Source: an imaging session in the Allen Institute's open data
# Motor cortex while a mouse fails at a brain-computer interface: cells that wait, cells that reach, and a neuron that fires too late

A mouse had to fire one chosen neuron in its motor cortex to pull a water port toward its mouth. It succeeded on only 14 of 92 trials. For most of the session that neuron was quiet, and the port crept forward on measurement noise, sometimes stopping just short of the reward position.

The failure separated things that a skilled mouse runs together: firing the neuron, sensing the port approach, reaching with the tongue and getting water. The neighbouring neurons distinguished among them. Five were busy during the wait and shut down during drinking. Seven looked like reward cells, but they fired without water, and fired hardest when the tongue met a port that was still distant and dry. One switched on when the port was taken away after a drink. The chosen neuron gave about half or more of its output just after trials had already been won.

## The circuit and the task

The 23 cells lay 125 µm deep in primary motor cortex, in upper layer 2/3, of a nine-month-old male mouse. They were excitatory neurons carrying the slow calcium indicator GCaMP6s and were imaged about 19 times a second. Neurons in this layer combine input from sensory cortex and thalamus, excite one another, and drive the deeper cells that send commands out of the cortex. The experimenter picked these 23, so their proportions are not a census of the layer.

Each trial began with the port withdrawing and a tone. For the next 10 s, fluorescence above a threshold in the "conditioned neuron" advanced the port in steps of about 0.7 mm. Nine steps brought it to the reward position, where a lick released water, and it could run one step closer. The next trial waited until the neuron was quiet. In a study of this task across 78 sessions, mice typically improved within tens of trials, and the conditioned neuron increased its activity more than its neighbours did (Daie et al., 2026, preprint). How much training this mouse had had is not recorded.

After a few minutes of rest and ten test pulses of stimulation light came two blocks, seven minutes apart. In the first, of 38 trials, each trial ended with about 2.3 s of the light, during which the cells could not be seen. The second, of 54 usable trials, had no light. Activity is given in noise units, where one unit is the standard deviation of a cell's measurement noise in a single image. A burst is a calcium rise above 2.5 units.

## The conditioned neuron

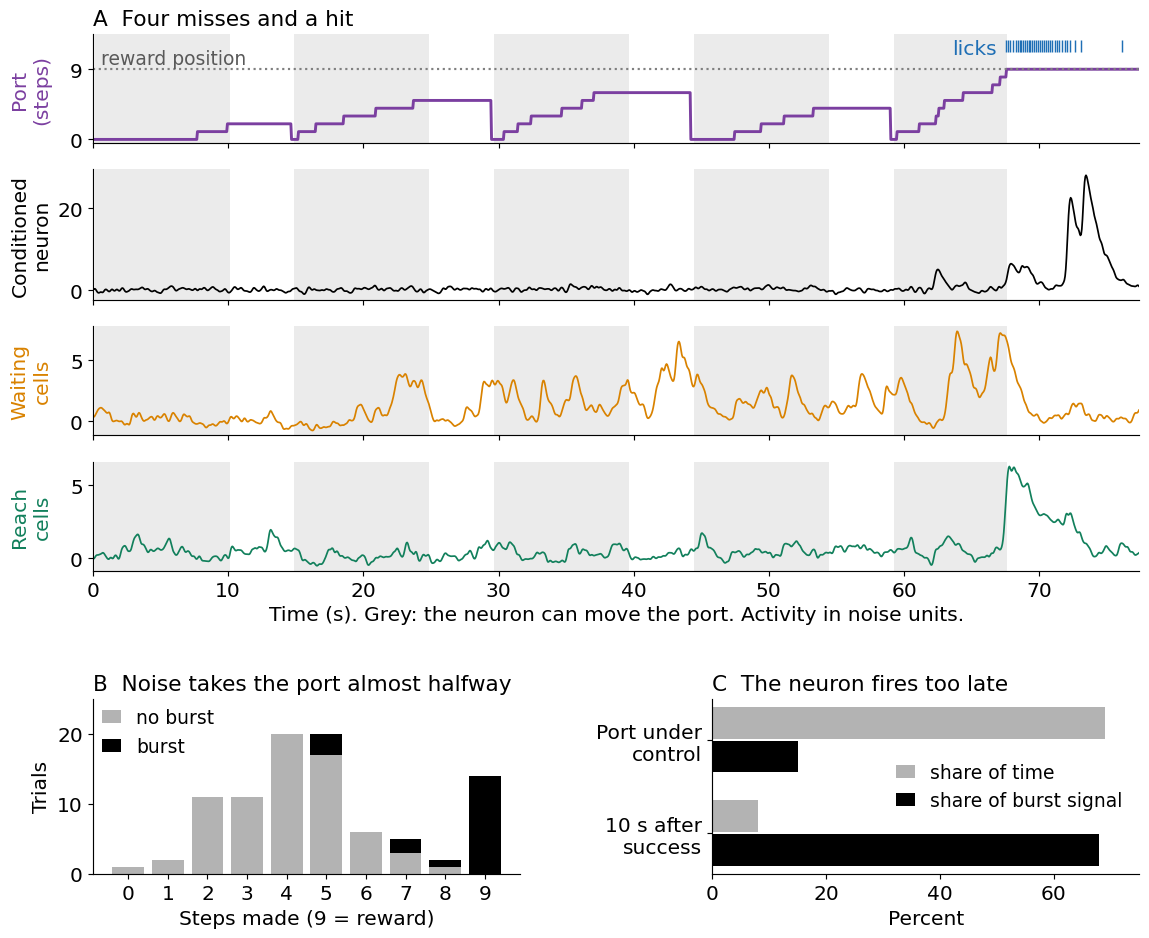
**1. Bursts won the rewards, but noise made most of the steps.** The conditioned neuron produced 1.7 bursts a minute during the task. It was in a burst at some point in the control period on 20 trials, and 14 of those were rewarded. None of the other 72 trials was.

Yet on those 72 trials the port still advanced four steps on average (panels A and B). The threshold sat only 1.3 noise units above the neuron's resting level, so chance flickers crossed it. The flicker before such a step lasted about a tenth of a second and lacked the slow decay that follows real firing. In all, 76% of steps came while the neuron was not bursting.

The mouse showed no convincing learning. The four quarters of the session yielded 3, 2, 3 and 6 rewards, a trend well within chance (p = 0.28). There is a hint in its favour: within each block, the share of control time the neuron spent bursting rose from 1–2% in the first half to about 6% in the second, and the second halves held 11 of the 14 rewards. Against that, the neuron burst more often at rest, 4.5 times a minute, than in the task, although it may have been chosen for being lively at rest.

One possible reason for the failure is that the feedback was mostly false. If three steps in four come without a burst, movement of the port tells the brain little about what it did right. Mice do learn the published task with a threshold lower still, however, so the rarity of bursts may matter more.

**2. The neuron fired most when firing was useless.** The periods in which it controlled the port made up 69% of the observed time but held only 15% of its burst fluorescence. The 10 s after each success made up 8% of the time and held 68% (panel C). The slow indicator exaggerates this, because the winning burst is still fading. Allowing for its decay and leaving out the single largest episode, the share after success was still 44–49%.

On 7 of the 14 rewarded trials the neuron peaked more than half a second after the water came. On four of the nine rewarded trials in the second block, it fired strongly more than 3 s after the water, around the time licking wound down. One of these bursts was the largest of the session, a tenfold rise in brightness. Because the next trial had to wait for quiet, these bursts stretched the usual 7 s pause to between 8 and 13 s.

The neuron was therefore capable of driving the port at full speed. It also burst strongly just after two near misses, without water, so its strongest input probably came from something the mouse did at the port. The tone did not recruit it, and the other cells' activity just before the tone did not predict success.

## Waiting, reaching and drinking

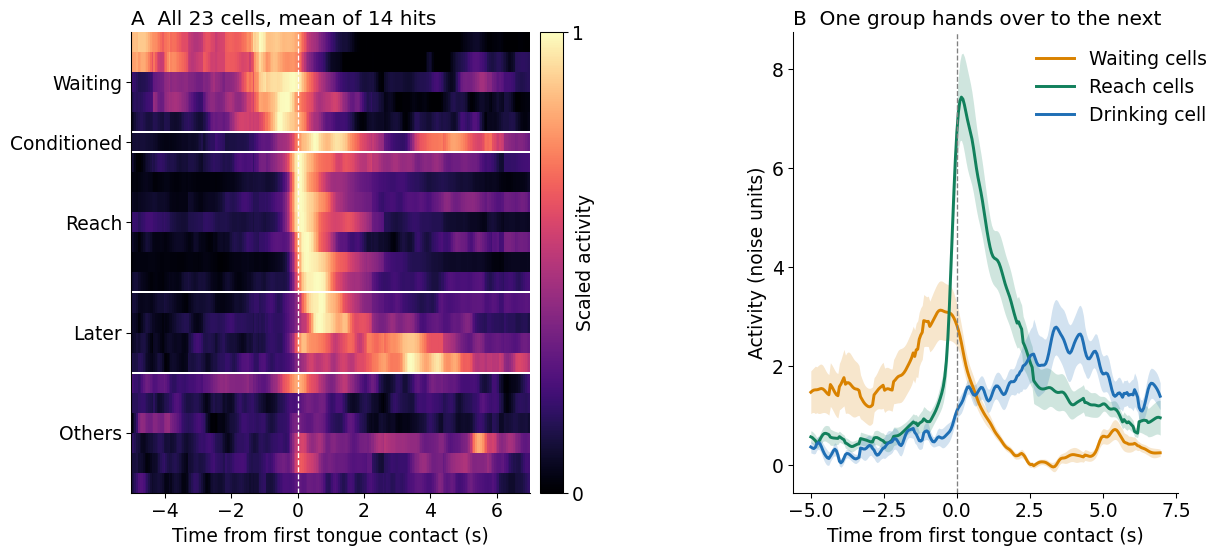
**3. Five cells were active during the wait and silenced during drinking.** These "waiting cells" fired together in irregular bouts, about five large ones a minute. They were active 5% of the time at rest and 16% of the time in the second block. Their mean pairwise correlation rose from 0.21 to 0.38, but was already that high during the test pulses, before any trial. On failed trials in the second block their activity sagged to 0.7 units at mid-trial and climbed to 1.5 just after time ran out.

In the same block they averaged 2.6 units shortly before a reward, then fell to 0.15 units 2–5 s after it, far below their overall mean of 1.2. Three of the five were individually suppressed beyond chance. Background fluorescence rose during drinking, so contamination from surrounding tissue would have worked against this fall. The two most active waiting cells also went quiet during unrewarded near misses that set off the reach cells described below, so water is probably not what silences them.

Their bouts seldom carried the conditioned neuron along. Only 8 of 64 large bouts came within 2 s of the start of one of its bursts, about what chance would give.

My guess is that these bouts accompany whisking, paw movements or general restlessness. They were not confined to attempts to move the port: in the second block the cells were busier in the pause after a failure than during the trial itself. The silence during drinking could come from the end of those movements, or from local inhibition recruited by the cells that fire next.

**4. The groups fired in a repeatable order around the first lick.** Two waiting cells were active for seconds beforehand. The other three reached half their peak 1.0–1.5 s before the tongue first touched the port, though this varied widely between trials. Seven "reach cells" then rose together, reaching half their peak 0.28 to 0.08 s before contact. Two further cells followed at about 0.1 and 0.3 s after contact. Another stayed active through licking, and the slowest, the "drinking cell", built up to a peak at 3.4 s. The order of these 16 cells held across alternate rewarded trials (rank correlation 0.87) and across the two blocks (0.80), mainly because the groups kept their places. Absolute times are uncertain by about 0.1 s.

The reach cells marked the start of licking much more than its continuation. In the second block their signal fell from 6.7 units at the peak to 1.9 units 2–3 s after contact, while the mouse was still licking almost seven times a second. The sequence probably follows successive actions: waiting, reaching, then lapping. It need not mean that each group excites the next.

Few cells were needed to tell when the mouse was licking. On a scale where 0.5 is chance and 1 is perfect, and on trials not used to fit the readout, a typical single cell scored 0.80, three cells 0.88, five cells 0.90 and all 23 cells 0.94. Much of this signal is diffuse. Three nearly silent cells together scored 0.87, probably because the axons and dendrites around them brighten during licking.

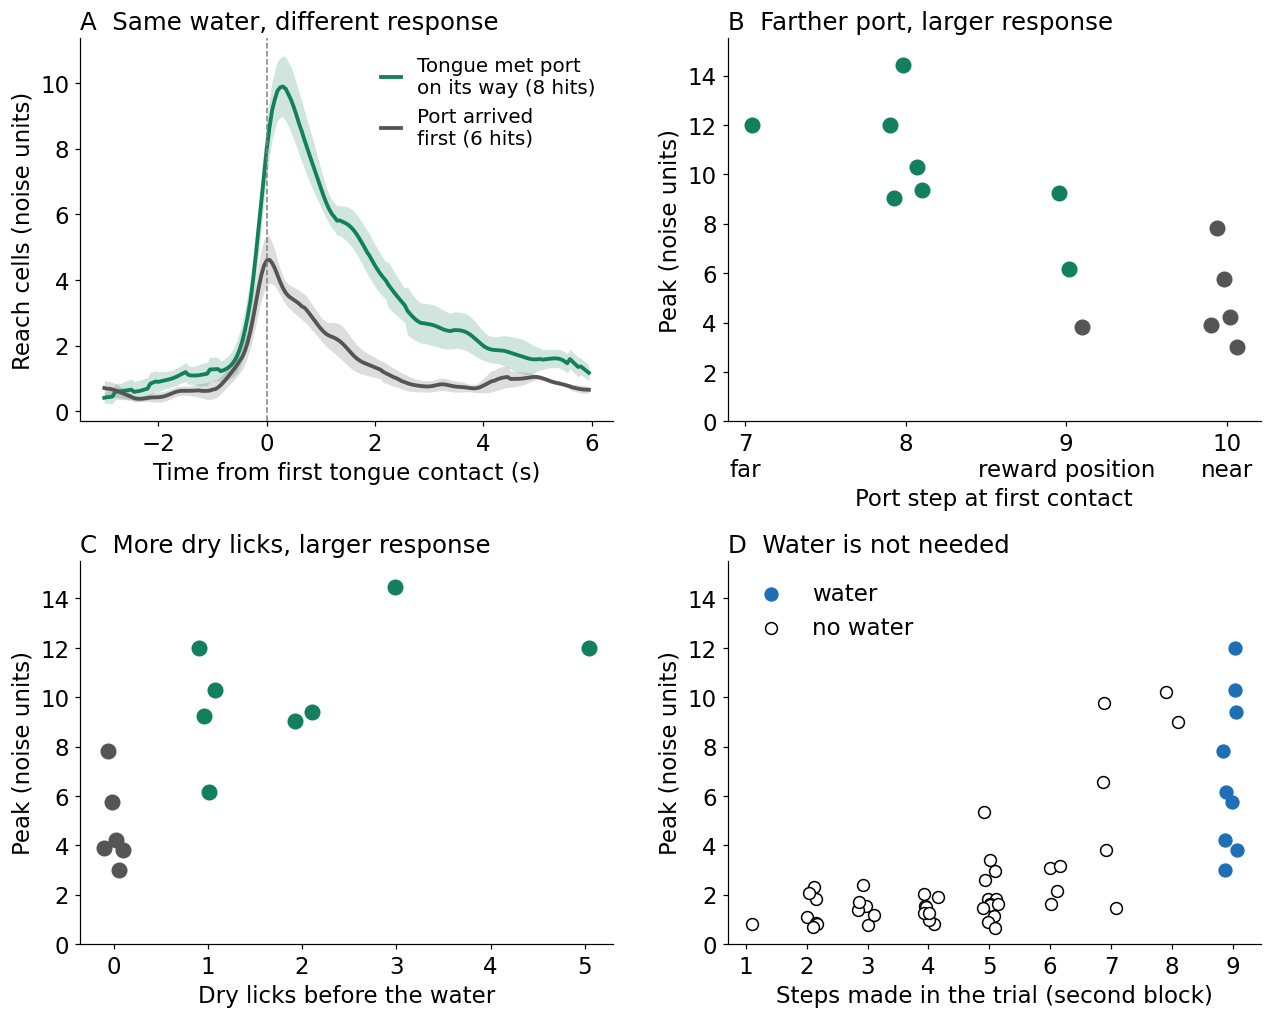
**5. The reach cells fired hardest for a distant, dry port, and did not need water.** Their rise began before the water on all 14 rewarded trials. On eight of these the tongue touched the port while it was still on its way, and the group peaked at a median of 9.8 units. On the other six the port arrived first, and the peak was 4.0 units (panel A; p = 0.001). The reward was the same, and the mouse made about 34 licks in both cases.

The farther away the port was at first contact, over a range of about 2 mm, the larger the response (panel B; rank correlation 0.84). Four of the seven cells showed this clearly, and the clearest, with a correlation of 0.93, supplied almost half of the difference. The conditioned neuron showed no such trend, and trial order did not explain the effect.

But an early tongue also met a dry port, for one to five licks, and the number of dry licks predicted the peak just as well (panel C; 0.83). The link with distance was weak before contact and became clear only afterwards. The cells may therefore signal a long reach, or may keep firing until a lick finds water, with the slow indicator adding up the result. These trials cannot separate the two.

Near misses confirmed that water was unnecessary (panel D). On six trials in the second block, time ran out after seven or eight steps. On four of them the reach cells peaked at 6.5–10.2 units, as high as on rewarded trials. The tongue touched the dry port on three of those four. On the other two near misses the tongue never touched the port, and the cells responded weakly. On the 39 trials that ended with the port farther away, the median peak was 1.6 units and only one exceeded 3.6, so the timeout itself was not the trigger.

The brain does shift during these events, by about 1.5 µm sideways. But when it shifted at least that much with the port far away, the reach cells averaged only 0.6 units. All seven responses also survived subtraction of the background seen in the nearly silent cells.

Other work shows that mice depend on a frontal part of motor cortex to correct the tongue when it reaches for a target and misses (Bollu et al., 2021). The pattern here fits a cortex that works hard on a long or fruitless reach and leaves steady lapping to the brainstem. That is an inference, because only contacts were recorded. The cells could equally serve the jaw, paw or postural effort that goes with straining toward the port.

## Signals carried by single cells

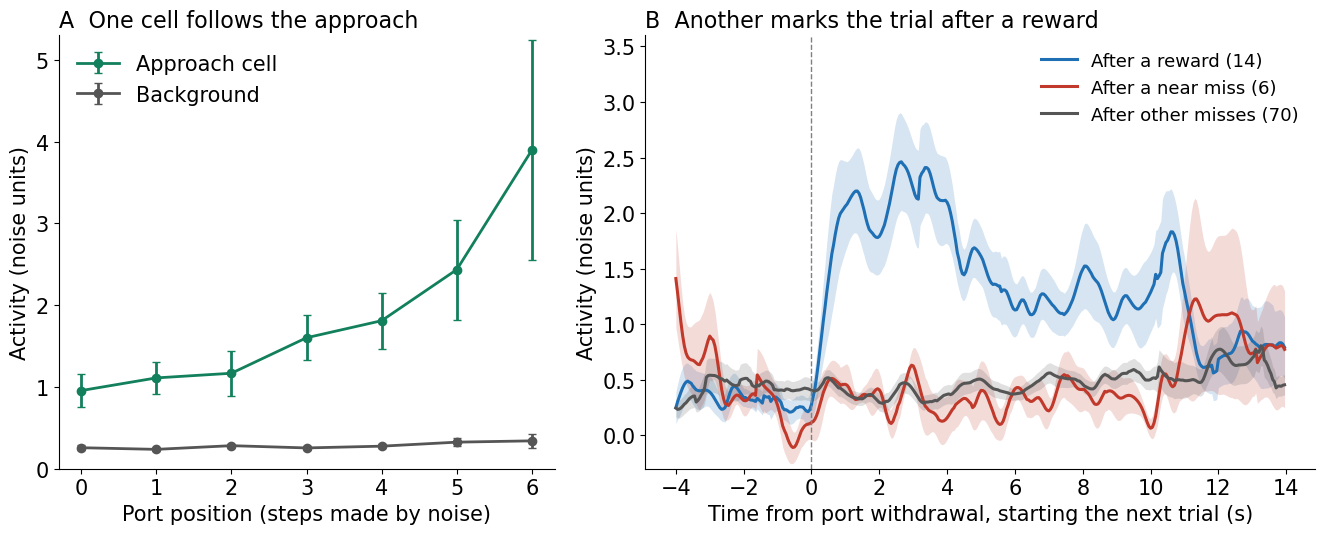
**6. The port's approach reached the cortex even when noise had caused it.** The steps made by noise amount to a nearly random experiment on sensory feedback. On trials without a burst, one of the reach cells grew more active as the port came closer, from 1.0 units at the starting position to 3.9 units on the nine trials that got to six steps (panel A). That is before any recorded licking.

This "approach cell" was not simply tracking elapsed time. Among trials compared at the same moment, each extra step added 0.7 units (p < 0.001), against about 0.06 in the background. Steps already taken predicted its activity, whereas steps still to come did not. The effect was clear only in the second block, at 0.9 units a step against 0.3 in the first, and the cell was an unreliable gauge on single trials.

The waiting cells responded weakly to individual steps. Their mean rose by 0.2 units within about a second, across 210 steps (p = 0.002), although no one cell was convincing alone. The conditioned neuron gave no response to a step.

In the published version of this task, a pole on the port lets the mouse feel its approach with the whiskers. Touch relayed from sensory cortex is thus a likely source, as is a growing readiness to lick. Either way, information about the port was arriving in this patch of cortex. The failure to learn is unlikely to reflect a mouse that had not noticed the port.

**7. One cell marked the trial that followed a reward.** This cell fired briefly as the port arrived and was then mostly quiet through the drink. When the port withdrew for the next trial, typically 7 s after the water, it usually rose within half a second. On average it stayed elevated for about 10 s (panel B).

On failed trials that followed a reward it averaged 1.5 units, against 0.3 on failed trials that followed a failure. This one cell revealed the previous outcome with a score of 0.97, where reward sequences shifted in time never exceeded 0.70. No other cell came close. The effect appeared in both blocks and had largely gone by the second trial after a reward. The tone and the withdrawal were not enough to cause it. After six near misses, when the port pulled back almost as far, the cell stayed near baseline.

Mouse motor cortex is known to carry the outcome of one attempt into the next (Levy et al., 2020). This cell is no simple memory store, however, because it was silent just before the withdrawal, when the mouse was usually still licking. Its early response averaged 2.9 units on the seven trials with a contact as the port began to leave, against 0.9 on the other seven (p = 0.004). After the four long pauses it came on only seconds later. My guess is that it reflects what the mouse does when a drink is cut short, such as licking the air or grooming.

## What did not respond

**8. Five cells had no clear role, the tone did little, and the light did not clearly change success.** Three cells were nearly silent throughout and showed mainly background. Two were vigorous but were not driven by the tone, the port or the water. One of these fired in episodes that ran across several trials. The other was active 27% of the time at rest, 7% in the first block and 1.5% in the second. It may prefer quiet wakefulness, although a slow change in focus could contribute.

The start of a trial, with its tone and port withdrawal, produced small average rises in only four cells, all under 0.7 units. Three were waiting cells and the fourth was the cell that marked previous rewards.

The mouse won 13% of trials with the light and 17% without, and the conditioned neuron burst 1.7 times a minute in both blocks. In the 1–2 s after the light, the waiting cells were about half as active as at the same point without it (p = 0.09), but the reach cells and the background dipped too. What the light did to the cells remains open. They were invisible during it, the light block came first, and the records do not say which light-sensitive protein the mouse carried.

## What the session suggests

In this one mouse, upper layer 2/3 of motor cortex was closely engaged with a task the animal could rarely do. Different cells followed the wait, the approach, the reach, the drink and its aftermath. The conditioned neuron sat on the wrong side of that sequence, driven most strongly once the port had arrived. I suspect that a conditioned neuron drawn from the waiting cells would have made the task easy, and that this one required the circuit to build a new link from only 14 successes. Whether the reach cells and the after-reward cell follow the tongue or some other part of the body is a question that video of the mouse could settle.

